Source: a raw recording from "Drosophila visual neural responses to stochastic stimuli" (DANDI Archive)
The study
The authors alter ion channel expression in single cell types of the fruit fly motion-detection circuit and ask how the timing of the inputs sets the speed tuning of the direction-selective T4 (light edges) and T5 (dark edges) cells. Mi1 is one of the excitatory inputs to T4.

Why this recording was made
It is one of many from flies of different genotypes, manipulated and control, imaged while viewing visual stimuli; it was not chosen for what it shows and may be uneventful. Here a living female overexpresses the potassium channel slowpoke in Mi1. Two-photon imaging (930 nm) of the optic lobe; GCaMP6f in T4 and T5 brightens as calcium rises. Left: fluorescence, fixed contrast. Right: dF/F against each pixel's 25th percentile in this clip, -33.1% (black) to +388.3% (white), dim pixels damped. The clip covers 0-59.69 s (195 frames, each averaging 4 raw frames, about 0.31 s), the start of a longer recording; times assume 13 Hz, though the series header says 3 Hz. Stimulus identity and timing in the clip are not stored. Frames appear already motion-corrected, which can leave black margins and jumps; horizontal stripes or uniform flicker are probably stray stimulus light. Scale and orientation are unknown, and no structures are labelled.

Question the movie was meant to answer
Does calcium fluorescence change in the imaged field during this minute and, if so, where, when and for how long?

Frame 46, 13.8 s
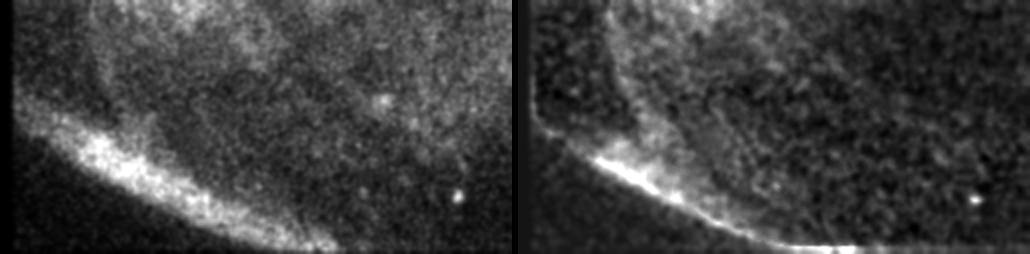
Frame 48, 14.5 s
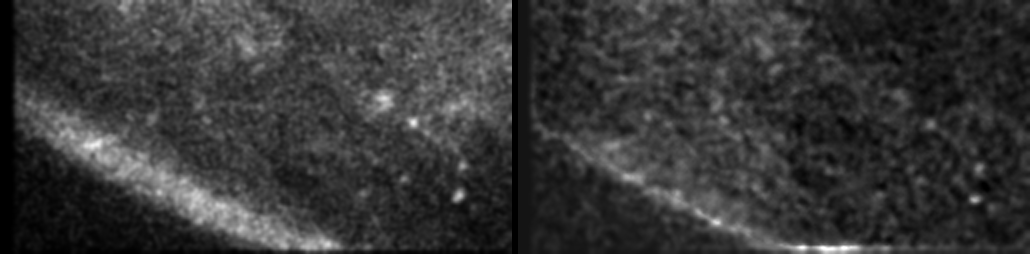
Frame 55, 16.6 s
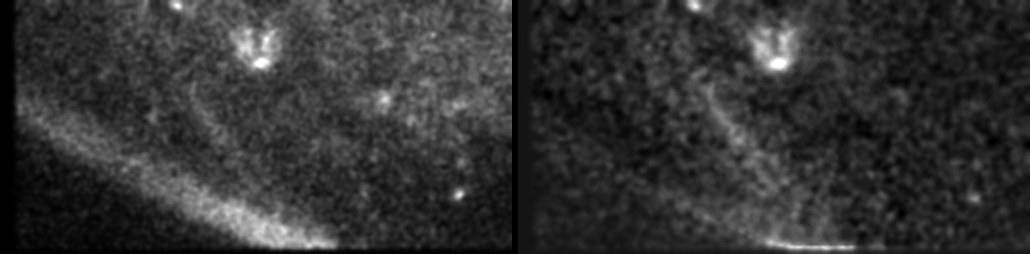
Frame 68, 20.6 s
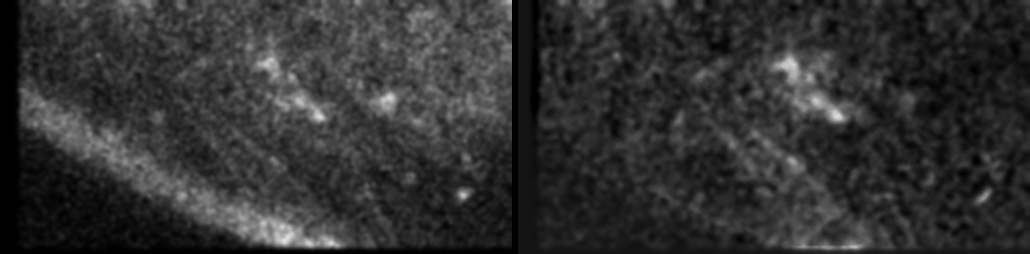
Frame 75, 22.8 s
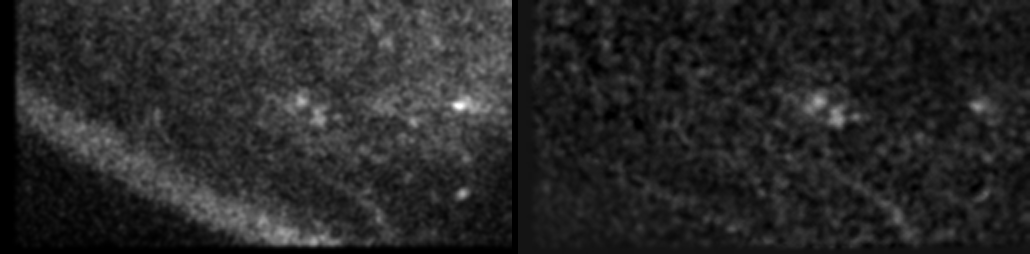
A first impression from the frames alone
After the fast sweep, activity drifts slowly back through terminals and axons. Frames: from 14.8 to 22.8 s activity moves from the branched arbor to the adjacent chain and then to its far pair, back toward the first process, while axon-like streaks shift the same way. This takes several seconds, against about 1.2 s for the fast sweep. The band stays weakly raised near one end and declines, without an equally clear travelling peak. Established: a single influx reported by GCaMP6f cannot last this long. Inference: slow visual motion, slow eye or gaze movement relative to a static pattern, or staggered sustained firing after the edge has passed. The background does not explain a second, slow sequence after each edge, and the reverse sweep leaves only a stationary tail.

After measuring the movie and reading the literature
Slow backward relay after one fast sweep
In one fly out of six, after one of two fast waves that crossed the motion-detecting nerve endings as the screen brightened, a row of endings lit up one after another in the opposite direction over about ten seconds, for a reason this recording cannot show.

First, what could not be tested. No eye, head or screen record exists, and the clip holds only two light-onset sweeps, so the cause of this event cannot be decided here. One test of my preferred mechanism came out against it.

The observation itself stands. Retinotopic T4/T5 terminals should light in turn as an edge passes, and frames 41-45 show this. Then, from frame 48 to 80, activity runs backward along a row from 78 to 168 px, roughly ten times slower. Five of five sites follow the order, with the last two tied, each lit for about 3-5 s at 1.7-3.0 dF/F over a baseline sd of 0.03-0.07. Axon streaks shift the same way. A check that does not depend on my drawn path also gives the order (Spearman 0.81), though weaker for the early part alone (0.55). Inactive landmarks move only 2-4 px, and averaging or baseline choice could not make such an ordered sequence, which is also visible in raw fluorescence.

The count is small: 1 of 2 light-onset sweeps, 1 of 6 flies. It does not follow each edge, as the reader wrote. The dark-going transition relights the same sites, which fade in place, and the second sweep leaves a weak tail. Two of five other flies have some terminal activity in this phase, a turning patch in a moving control and brief spots in a same-genotype fly, but 0 of 5 shows the relay. The few flies give no sign of a slowpoke effect.

Is it slow image motion? The slow sites match the opposite-direction second sweep (0.60) better than the first (0.34), and the brain was slightly displaced at the time. But the margin barely exceeds 108 shifted-map nulls (0.26 against 0.24), and the dark transition, moving in the first sweep's direction, matches as well or better (0.66, or 0.48 with residual removed). Landmark position does not follow the activity, and a simple gaze return has the wrong sign. Stray light was also not steady in this movie, and the last phase overlaps the start of the dark-going change.

I therefore rate staggered sustained firing of fixed terminals highest (42%), self-generated image motion next (33%) and a screen change third (15%). All three are inference. The nearest known work opened shows that flies move their retinas and that this drives motion-sensitive cells (PMC10103069); it does not show this relay. Searches found no such report, but the source paper's full text was unavailable. The rest of the recording, with repeated trials, would be the first test.

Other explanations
1. Slow image motion from the fly's own retina, head or body: about 33%. For: orderly retinotopic progression; brain displaced 2-4 px from about frame 44 to 71 (n=1); slow map matches the opposite-direction second sweep better than the first (0.60 vs 0.34). Against: this match is weak evidence. The difference (0.26) only just exceeds the largest of 108 shifted-map nulls (0.24), and the dark-going transition, which runs in the FIRST sweep's direction, matches the slow map at least as well (0.66; 0.48 with residual removed) and matches the early part better than the second sweep does (0.50-0.56 vs 0.45). A separate opposite-direction layer is therefore not shown. A simple return of gaze also has the wrong sign; gaze would have to keep moving in the edge's direction.
2. A change on the screen: about 15%. For: dark-corner light in the main movie was not steady. Relative to the plateau it fell from 1.1 (frames 46-55) to 0.93 (56-60), 0.82 (61-65), 0.62 (71-75) and 0.50 (76-80). In rec_15983134 and rec_15982470 it held near 1.0 to frame 65, then fell. So the pair phase (66-80) overlaps the start of the dark-going change. Against: arbor-to-chain order precedes that fall in those two flies, neither of which shows a relay; the main corner may contain tissue fluorescence.
3. Tissue drift, focus or registration: about 4%. Against: inactive spots stable to 2-4 px.
4. Slow GCaMP decay after the fast sweep: about 4%. Against: later sites rise again 15-25 frames after their fast peak.
5. Slowpoke overexpression in Mi1: about 2%, hardly testable with three overexpressing flies. Against: absent in 2 of 2 other overexpressing flies; the nearest resemblance is in a control.

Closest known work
Nearest: PMC10103069 (passages opened). Head-fixed flies move their retinas smoothly with visual motion and in saccades on stationary scenes; receptive fields shift and HS/VS cells respond to tiny movements. Same: self-generated image motion can drive the motion pathway. Differs: whole-cell HS/VS recordings, no reverse relay in T4/T5 terminals. What is left as new is only the relay itself, seen once.
- PMC8769539 (passages opened): retinotopic direction-tuned maps of T4/T5 terminals, mapped with moving edges; no post-edge sequence in the passages read.
- PMC10522332 (passages opened): flies turn against a stimulus after about 1-2 s; T4/T5 calcium plateaus during preferred gratings and early direction-selective cells show no reversal. Behaviour during motion, not post-edge activity.
- PMC5737883 (passages opened): reverse-phi in T4/T5 dendrites; not similar.

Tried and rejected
- Drift/focus: rejected with two inactive landmarks.
- My first reading, that the slow row is a separate layer tuned to the opposite direction: withdrawn, because the dark-going transition in the first sweep's direction matches the slow map as well or better, and the null margin is slim. Lateral offset of first-sweep peaks was 22-37 px in 6 of 7 bins, but slow and second-sweep peaks agreed in only 5 of 7, and the path was drawn along the slow sites.
- My first statement that the screen light was steady during the sequence: withdrawn.
- My first statement that three other flies were fully clean: narrowed. rec_15982427 has brief terminal spots at frames 50, 56-58 and 64.
- Grid positions lit at least 6 frames in a row, frames 49-70: main 291 of 3081; others 2, 0, 3, 122, 29. The 29 (rec_15982470) look like a diffuse elevation; the 122 (rec_15982935) include a real patch plus motion artefact.
- rec_15982935 patch: peak row position 139 (frame 48), 77 (60), 104 (70), 110 (76), so it turns back; registration r about 0.7.
- Linear fits of fast-sweep speed were poor.
- Processing: 4-frame averaging, 1 px smoothing and the 25th-percentile baseline could blur onsets by about a frame and scale amplitudes, but could not create a 20-frame ordered relay that is also visible in the fluorescence panel. Projection is not involved. The one-minute excerpt does limit the count to two cycles.

